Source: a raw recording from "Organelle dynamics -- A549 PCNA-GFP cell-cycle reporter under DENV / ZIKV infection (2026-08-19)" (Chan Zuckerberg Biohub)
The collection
Live A549 human lung adenocarcinoma cells, endogenously tagged with PCNA-GFP, were left uninfected or infected with Dengue or Zika virus at MOI 5 (70,000 cells seeded per well) and imaged in 3D on the mantis label-free and light-sheet microscope. With this marker, 25 fields were filmed per condition, one well each.

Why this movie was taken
It is one field of the uninfected control, well B2, not chosen for what it shows; it may be uneventful. Left: PCNA-GFP fluorescence (white), reporting DNA replication foci, a cell-cycle S-phase reporter. Right: label-free phase of the same field, one plane. 67 frames, 30 min apart, 5 to 38 h after the plate's other wells were infected; this well received no virus. 0.227 µm per pixel. Fluorescence is a projection that may not span the cells' whole depth, reduced in size, at gamma 0.55 and fixed contrast; the brightest parts can saturate. Bleaching, drift and focus are uncorrected. The archive's virtual stains are not shown. Fields of one well can overlap, so they are not independent replicates.

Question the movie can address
How do the PCNA signal, the nuclei and the cells behave over time without infection, as a baseline for the infected wells?

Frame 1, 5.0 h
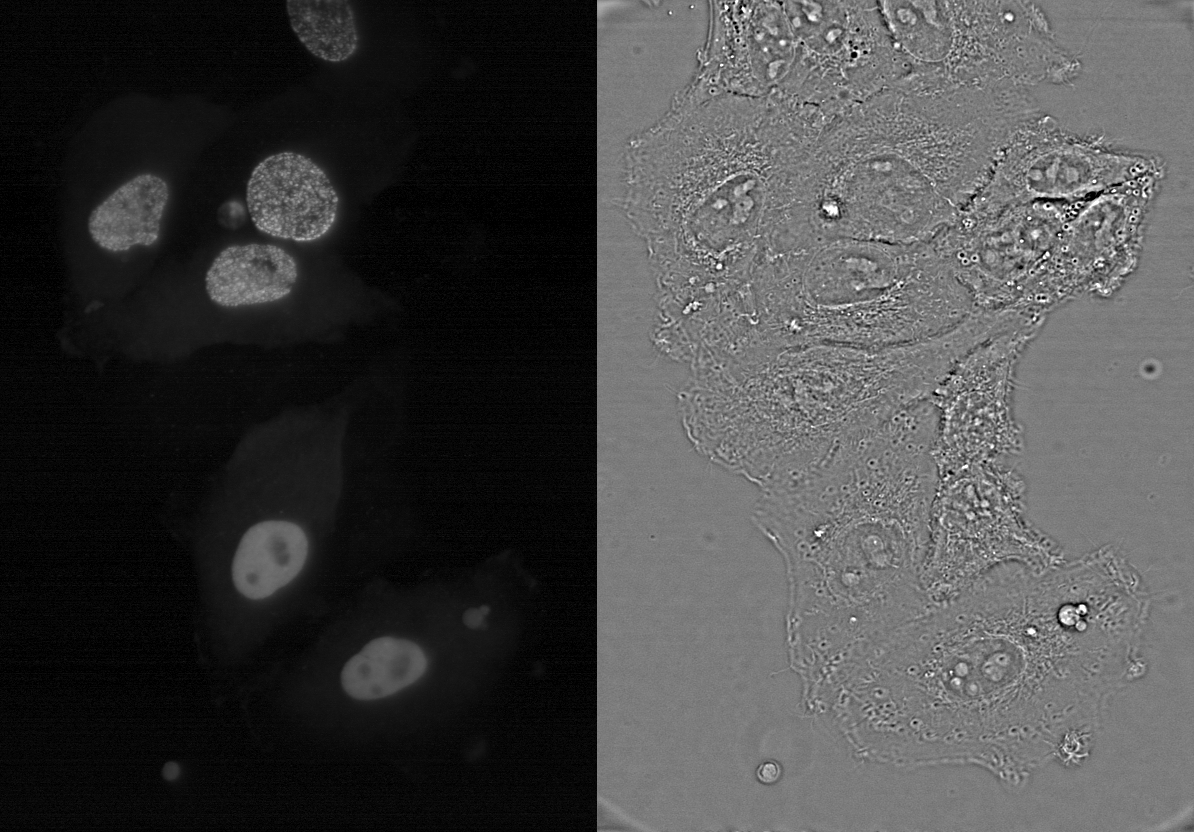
These A549 cells form a loose epithelial island, each spread thin around a nucleus with prominent nucleoli. PCNA is the ring-shaped clamp that tethers DNA polymerases to the template. Outside S phase it lies diffuse in the nucleoplasm; during S phase it is loaded at replication forks and gathers into foci, known from other work to be many and fine early, then perinuclear and perinucleolar, then few and large late [PMC3447815]. The movie asks how this cycle, division and cell survival run without virus, as the baseline for the dengue and Zika wells.

The cells are unsynchronised. Four nuclei at the upper end of the island carry many small PCNA foci, so they are replicating DNA, probably in early to mid S; the large round one has the crispest foci, some along its rim. Two nuclei lower down hold smooth PCNA excluded from the nucleoli, which fits G1 or G2; one frame cannot say which. Several neighbours with clear nuclei in phase show almost no PCNA-GFP, perhaps because they are untagged or quiescent with little PCNA, so the reporter covers only part of the population. No cell has rounded for mitosis, though one GFP-dark nucleus in the middle is granular without clear nucleoli and could be in prophase. The cells are flat and attached, with open substrate beside them to spread into.

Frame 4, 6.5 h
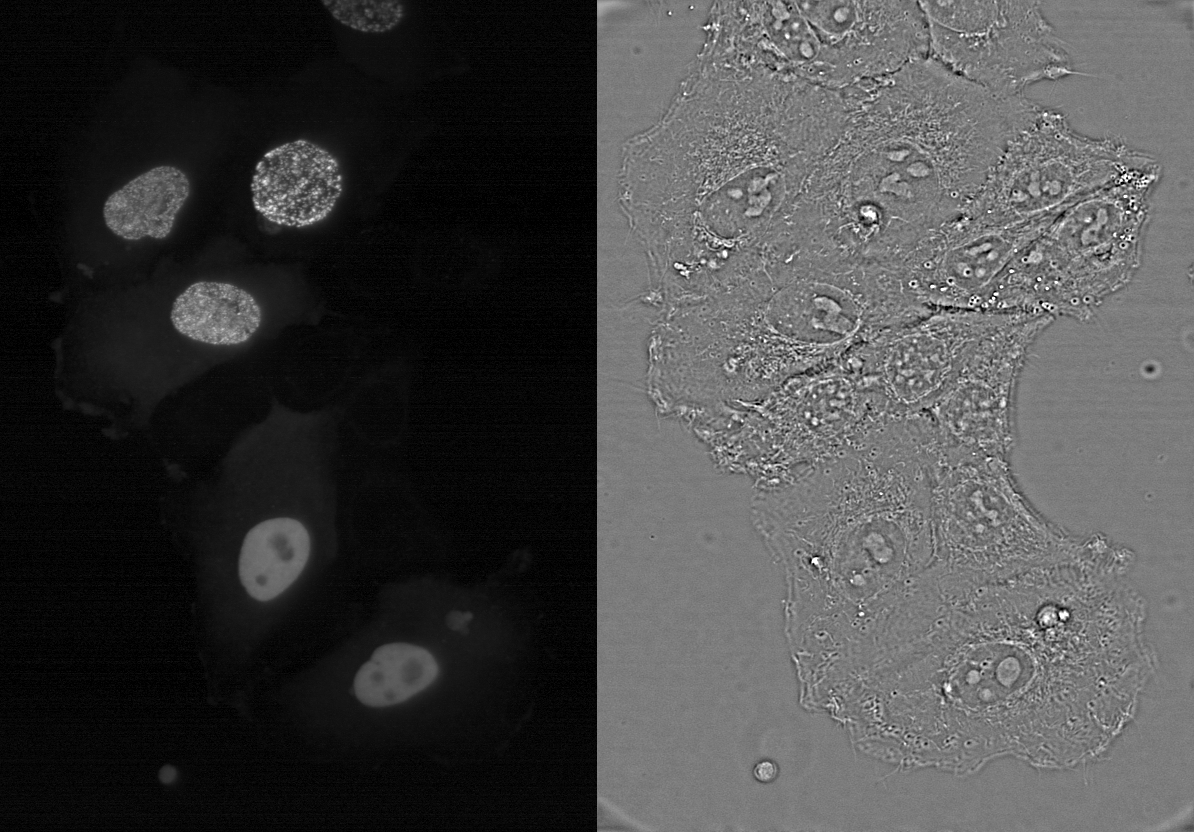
A cell in the middle of the island divided. It was flat at 5.0 h. By 5.5 h it had rounded up, leaving retraction fibres on the substrate and a tether toward its neighbours, and an irregular band of condensed chromosomes crossed its body, as expected around prometaphase or metaphase. By 6.0 h it had separated unevenly: one daughter was still round while its sister had already flattened beside it. By 6.5 h two flattened daughters lie side by side, each with a nucleus holding several small nucleolus-like bodies, as expected when nucleoli re-form after mitosis. Rounding and respreading took under 1.5 h. Neighbouring cells pushed lamellae toward the vacated space.

This cell and its daughters have almost no PCNA-GFP, so quiescence cannot explain its darkness as I suggested; it is probably untagged or has lost expression.

In the large round nucleus, PCNA foci became coarser and brighter while the nucleoplasm between them darkened, with more along the rim, so more of the clamp is clustered at replication sites, which fits progress toward mid S. The other replicating nuclei keep finer foci, and the two lower nuclei stay smooth, still G1 or G2.

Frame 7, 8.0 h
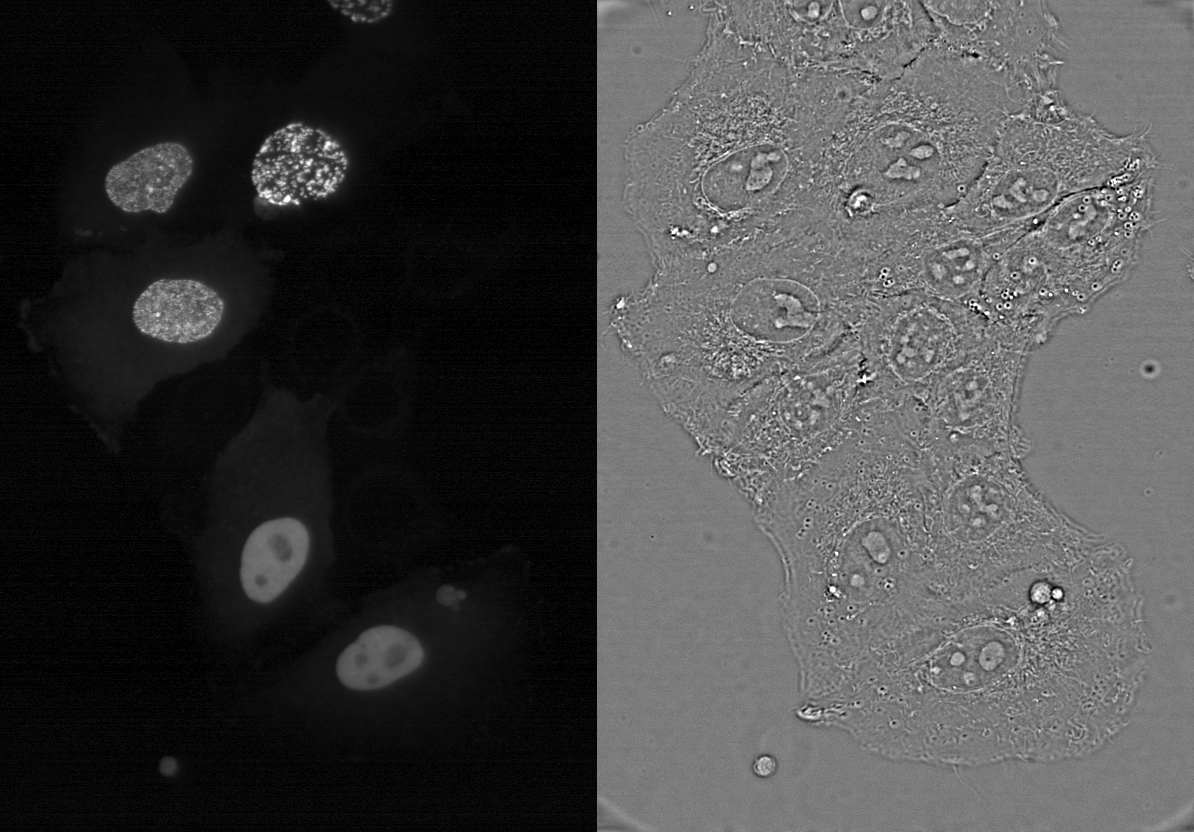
The large round nucleus keeps moving through S phase. Its PCNA foci have become fewer, larger and brighter with darker nucleoplasm between them, step by step rather than as flicker, so more of the clamp now sits in clusters of forks. This suggests mid S going toward late, when heterochromatin is copied. The nucleus cut off at the top edge also has coarser foci. The other two replicating nuclei change little and keep mostly fine foci, still probably early to mid S. The two lower nuclei stay smooth with dark nucleoli, so neither has visibly entered S.

The lower of the two fine-focus cells is migrating outward. Its leading edge advanced onto bare substrate while its inner edge withdrew, carrying the nucleus along, and neighbours kept contact rather than leaving a gap.

The GFP-dark nuclei in the middle of the island, including the recent daughters, show clearer outlines and somewhat larger nucleoli, as expected if small nucleoli fuse in G1, though focus may contribute. No cell divided or died.

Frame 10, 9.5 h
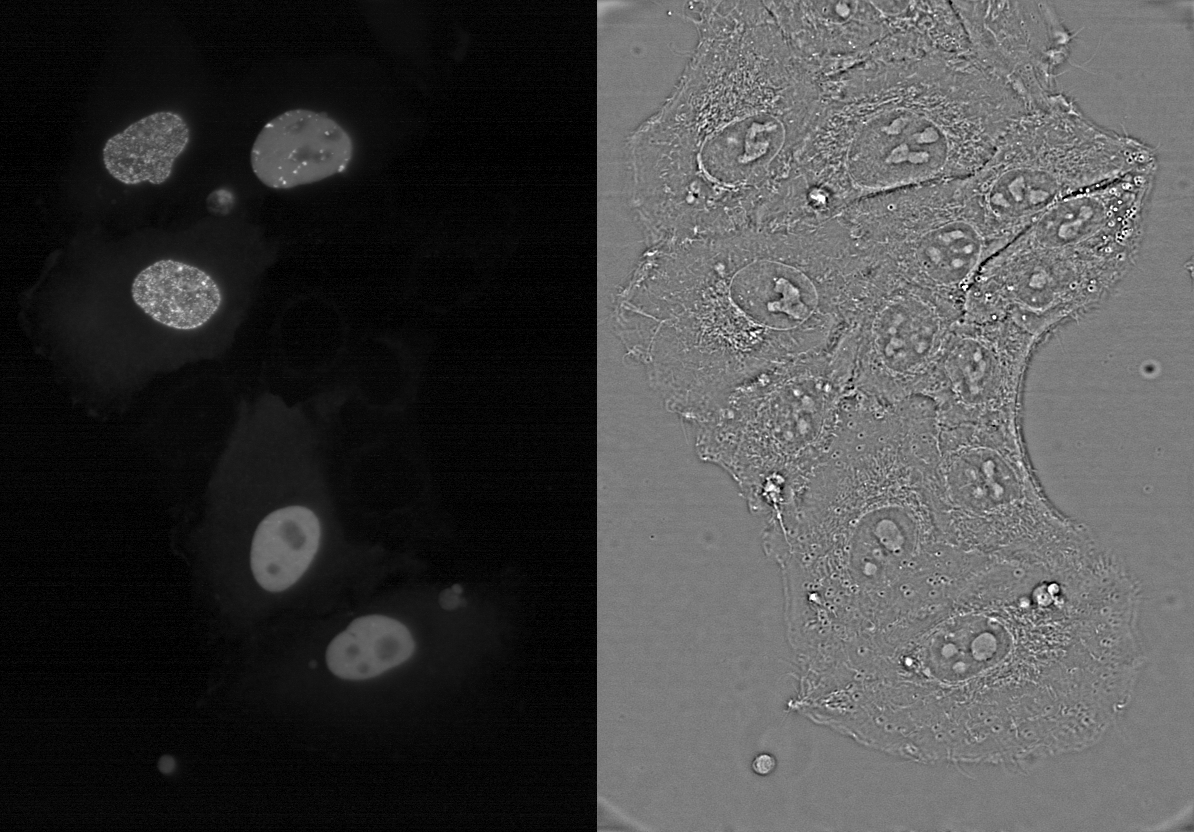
The large round nucleus is finishing replication and probably entering G2. Its PCNA foci were still becoming fewer and larger at 9.0 h, in otherwise dark nucleoplasm; by 9.5 h only a few small ones remain, mostly at the rim and around the nucleoli. The nucleoplasm brightened as the foci vanished, so the clamp was mostly unloaded into the soluble pool rather than lost. The last foci probably mark late-copied heterochromatin. Since it completed this within 4.5 h, it was probably nearer mid S at 5.0 h than my "early to mid". The nucleus at the top edge looked smooth at 9.0 h before leaving view, suggesting the same exit.

The migrating cell's nucleus gained brighter foci over a fine background, so it is advancing through S more slowly; its upper neighbour remains finely speckled, and the two lower nuclei smooth.

The island's concave free edge became a smoother arc, probably through actomyosin tension. No cell divided or died.

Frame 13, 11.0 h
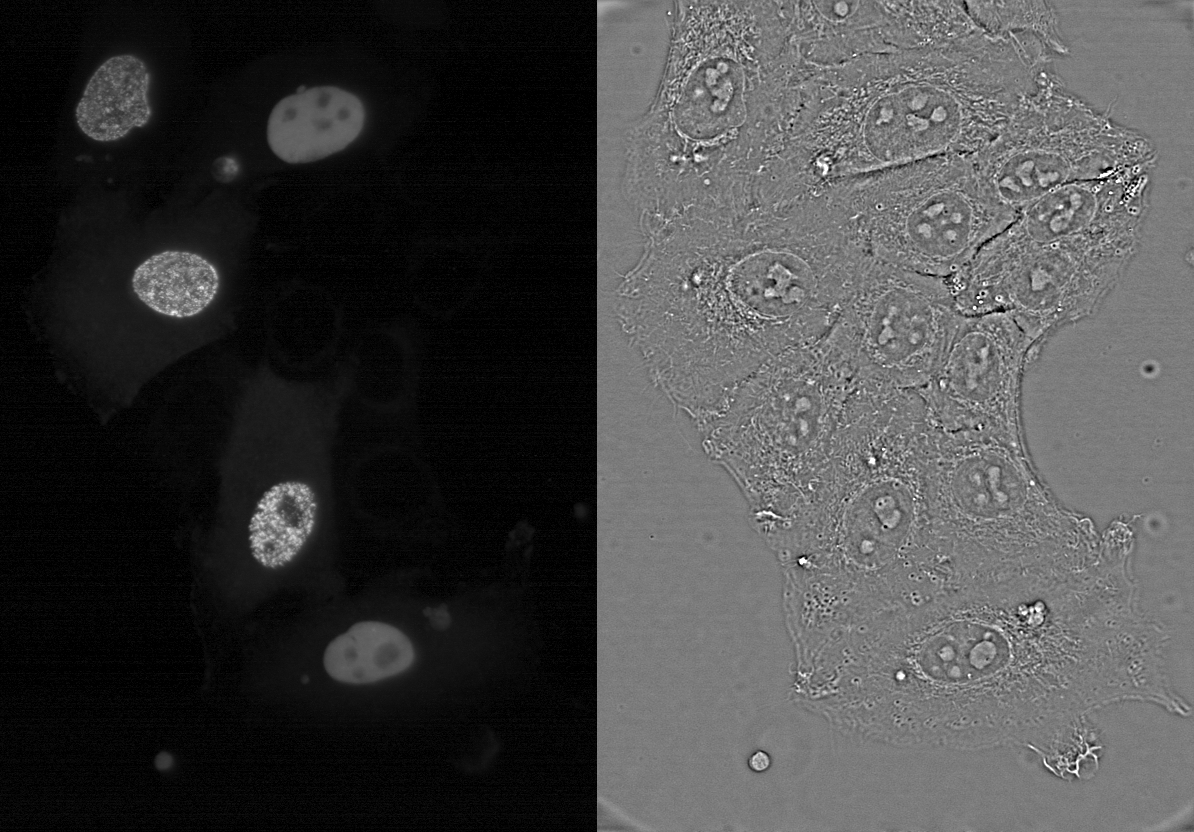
The upper of the two smooth nuclei at the lower end of the island has entered S phase, so it was in G1, not G2. Its PCNA turned grainy at 10.0 h and by 10.5 h had gathered into bright foci across the nucleoplasm, sparing the nucleoli, a pattern that persists at 11.0 h. As origins fire, the clamp is probably being loaded from the soluble pool. Because these foci are already bright and fairly coarse soon after onset, brightness alone is a poor guide to S stage here. Its lower neighbour remains smooth, still G1 or G2.

The large round nucleus lost its last foci by 10.0 h and has stayed smooth, supporting entry into G2. The migrating cell's few brighter foci did not build up; its dense speckling persists, weakening my claim that it was advancing through S.

The lowest cell replaced its rounded margin with a pointed protrusion and a nearby ruffled process, probably exploring the substrate. No cell divided or died.

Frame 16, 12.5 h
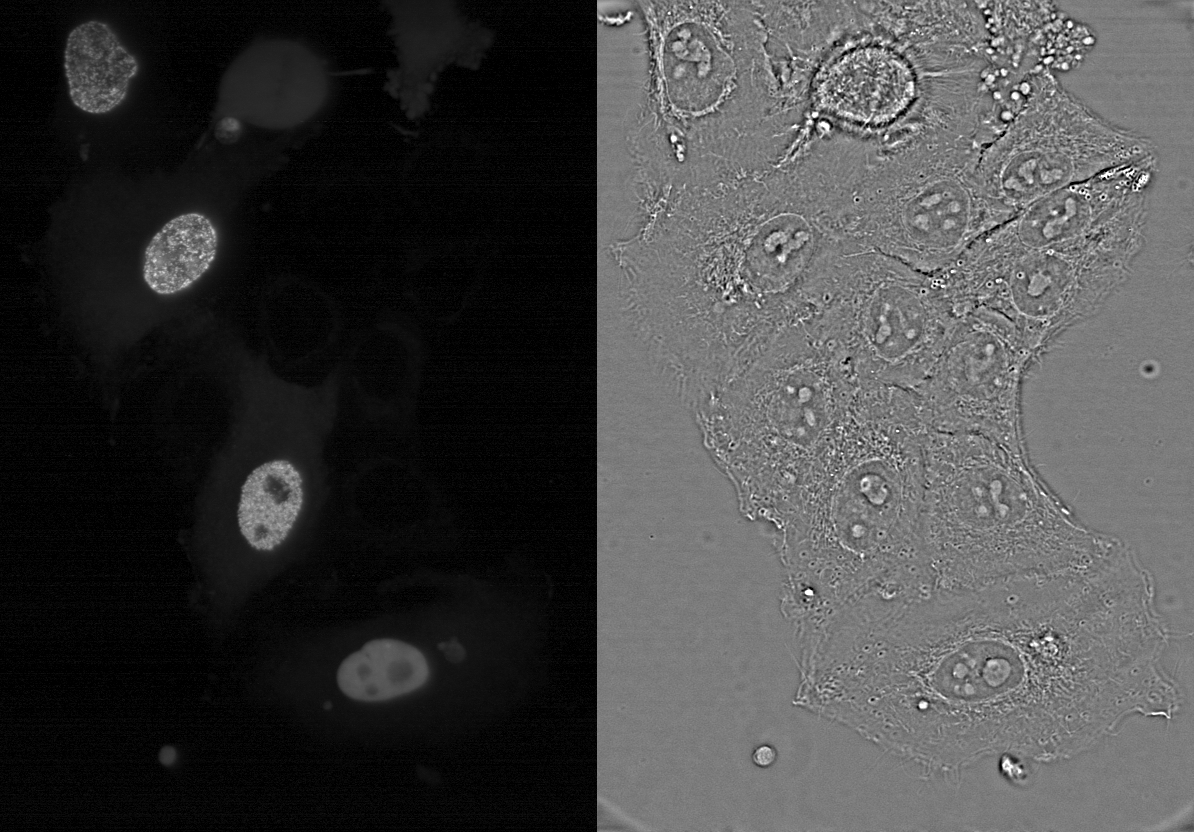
The large round nucleus's cell has entered mitosis, confirming that it was in G2. At 12.0 h its nucleolar shadows were fading and its PCNA dimming, which fits late prophase. By 12.5 h the cell had rounded up on retraction fibres and PCNA filled it faintly, so the nuclear envelope has broken down and the nuclear pool has diluted into the cytoplasm. A thin PCNA-poor line crosses the cell's middle, probably the chromosomes aligned on a metaphase plate. Its last foci were gone by 10.0 h, giving a G2 of about 2 to 2.5 h, close to the 2.2 h found for HeLa by the same measure [PMC3447815].

The cell that entered S phase at about 10.0 h has replaced its coarse foci, step by step, with a dense fine speckle, probably as more origins fire. The migrating cell and its upper neighbour remain speckled; the lowest nucleus is still smooth.

The lowest cell withdrew its pointed and ruffled processes and spread a broad lamella instead. Beside the mitotic cell, a blebbing cell margin appeared at the top edge, with PCNA spread through its cytoplasm. It is probably a second cell leaving mitosis, perhaps the one whose nucleus at the top edge left S phase at 9.0 h, although its nucleus is out of view and retraction or death cannot be excluded.

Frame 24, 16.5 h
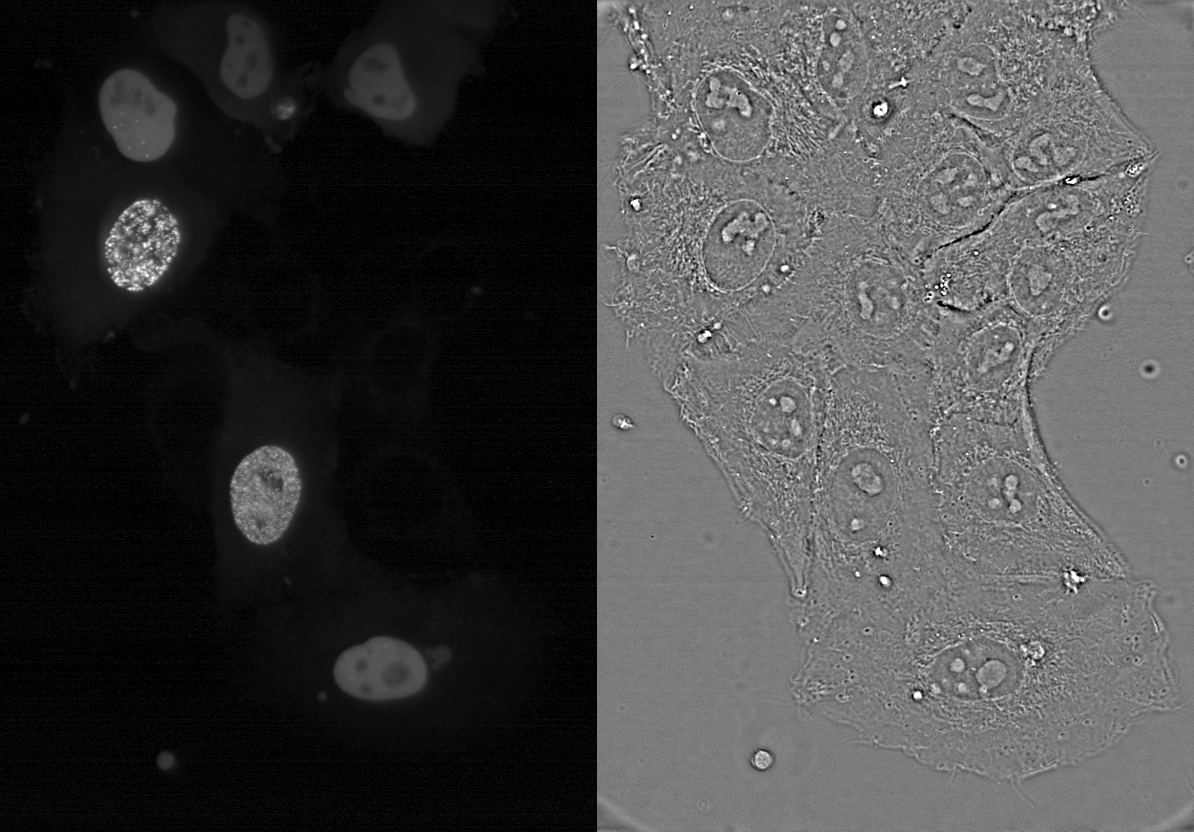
The mitotic cell has completed division, and its daughters are in early G1. By 13.0 h two blebbing cells lay side by side, each with a faint nucleus just emerging from the PCNA still spread through it; by 13.5 h both nuclei clearly outshone the cytoplasm and showed dark nucleoli, so nuclear envelopes had re-formed and import was recovering the clamp. The daughters flattened and moved apart, and their nuclei stay smooth and dimmer than others, as expected if the parent's PCNA was shared.

The migrating cell's upper neighbour is leaving S phase. Its foci coarsened through 15.5 h, then thinned to scattered spots in brightening nucleoplasm at 16.0 h, with only a few points left at 16.5 h. Already replicating at 5.0 h, it spent at least 11 h in S, and the final unloading took about 1 h. The migrating cell follows, its fine speckle coarsening steadily, which now supports progress toward mid to late S.

The nucleus that began S at about 10.0 h remains finely speckled, and the lowest remains smooth. The ragged cell at the top edge lost most of its blebs and stayed attached, which fits respreading after division better than death, but its nucleus never came into view.

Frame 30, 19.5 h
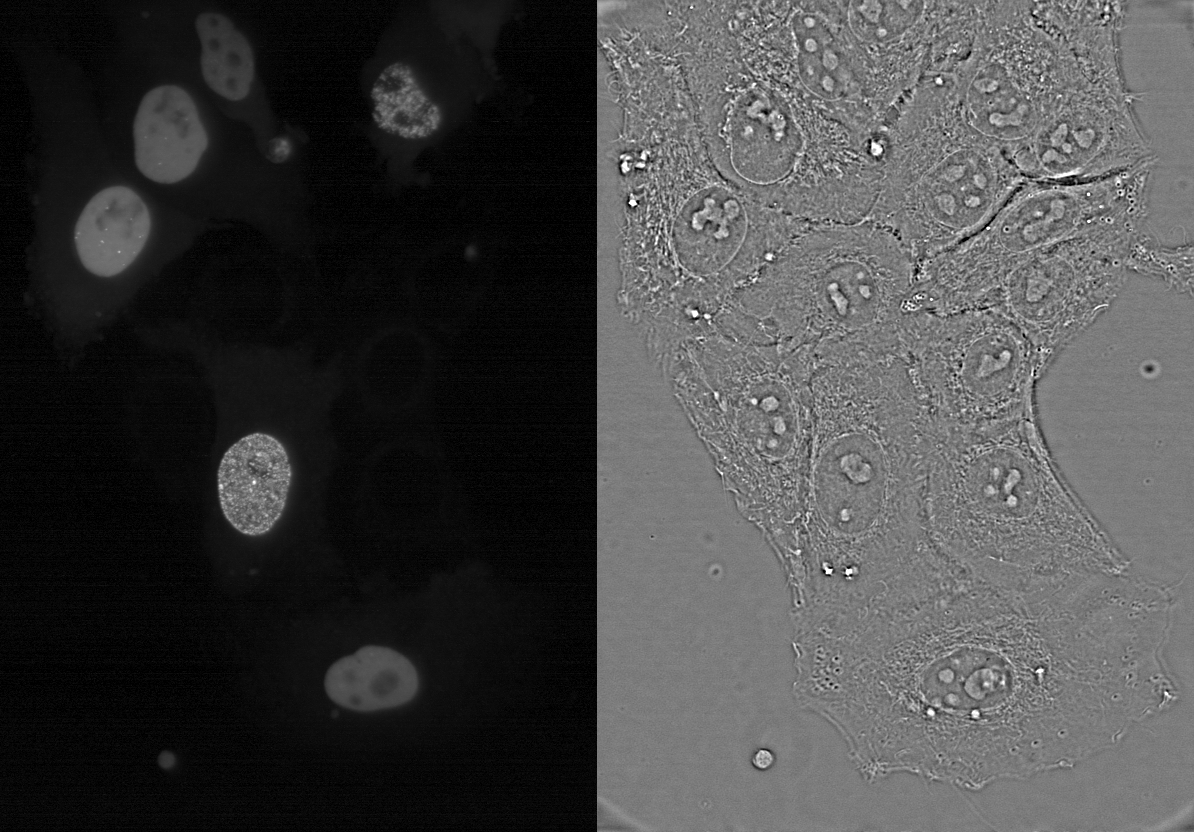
The migrating cell has finished bulk DNA replication and is entering G2. Its PCNA foci became fewer and brighter through 17.5 h, thinned to sparse large spots in brightening nucleoplasm by 18.0 h, and collapsed to a few points by 18.5 h. Unloading most of the late-S clamp therefore took about 30 min, after at least 13 h in S. Its upper neighbour has lost nearly all its residual points, supporting G2.

The nucleus at the upper end beside the GFP-dark cells, apparently one daughter of the earlier division, has entered S. It was smooth to 18.0 h and carries bright, fairly coarse foci by 18.5 h, which implies a G1 of about 5 to 6 h; its apparent sister stays smooth. Such foci at onset repeat the pattern seen at 10.5 h.

The nucleus that began S at about 10.0 h remains densely speckled after 9.5 h. The lowest has been smooth for 14.5 h, far beyond the G2 measured here, so prolonged G1 or quiescence is likelier, though G2 arrest is possible. No cell divided or visibly died.

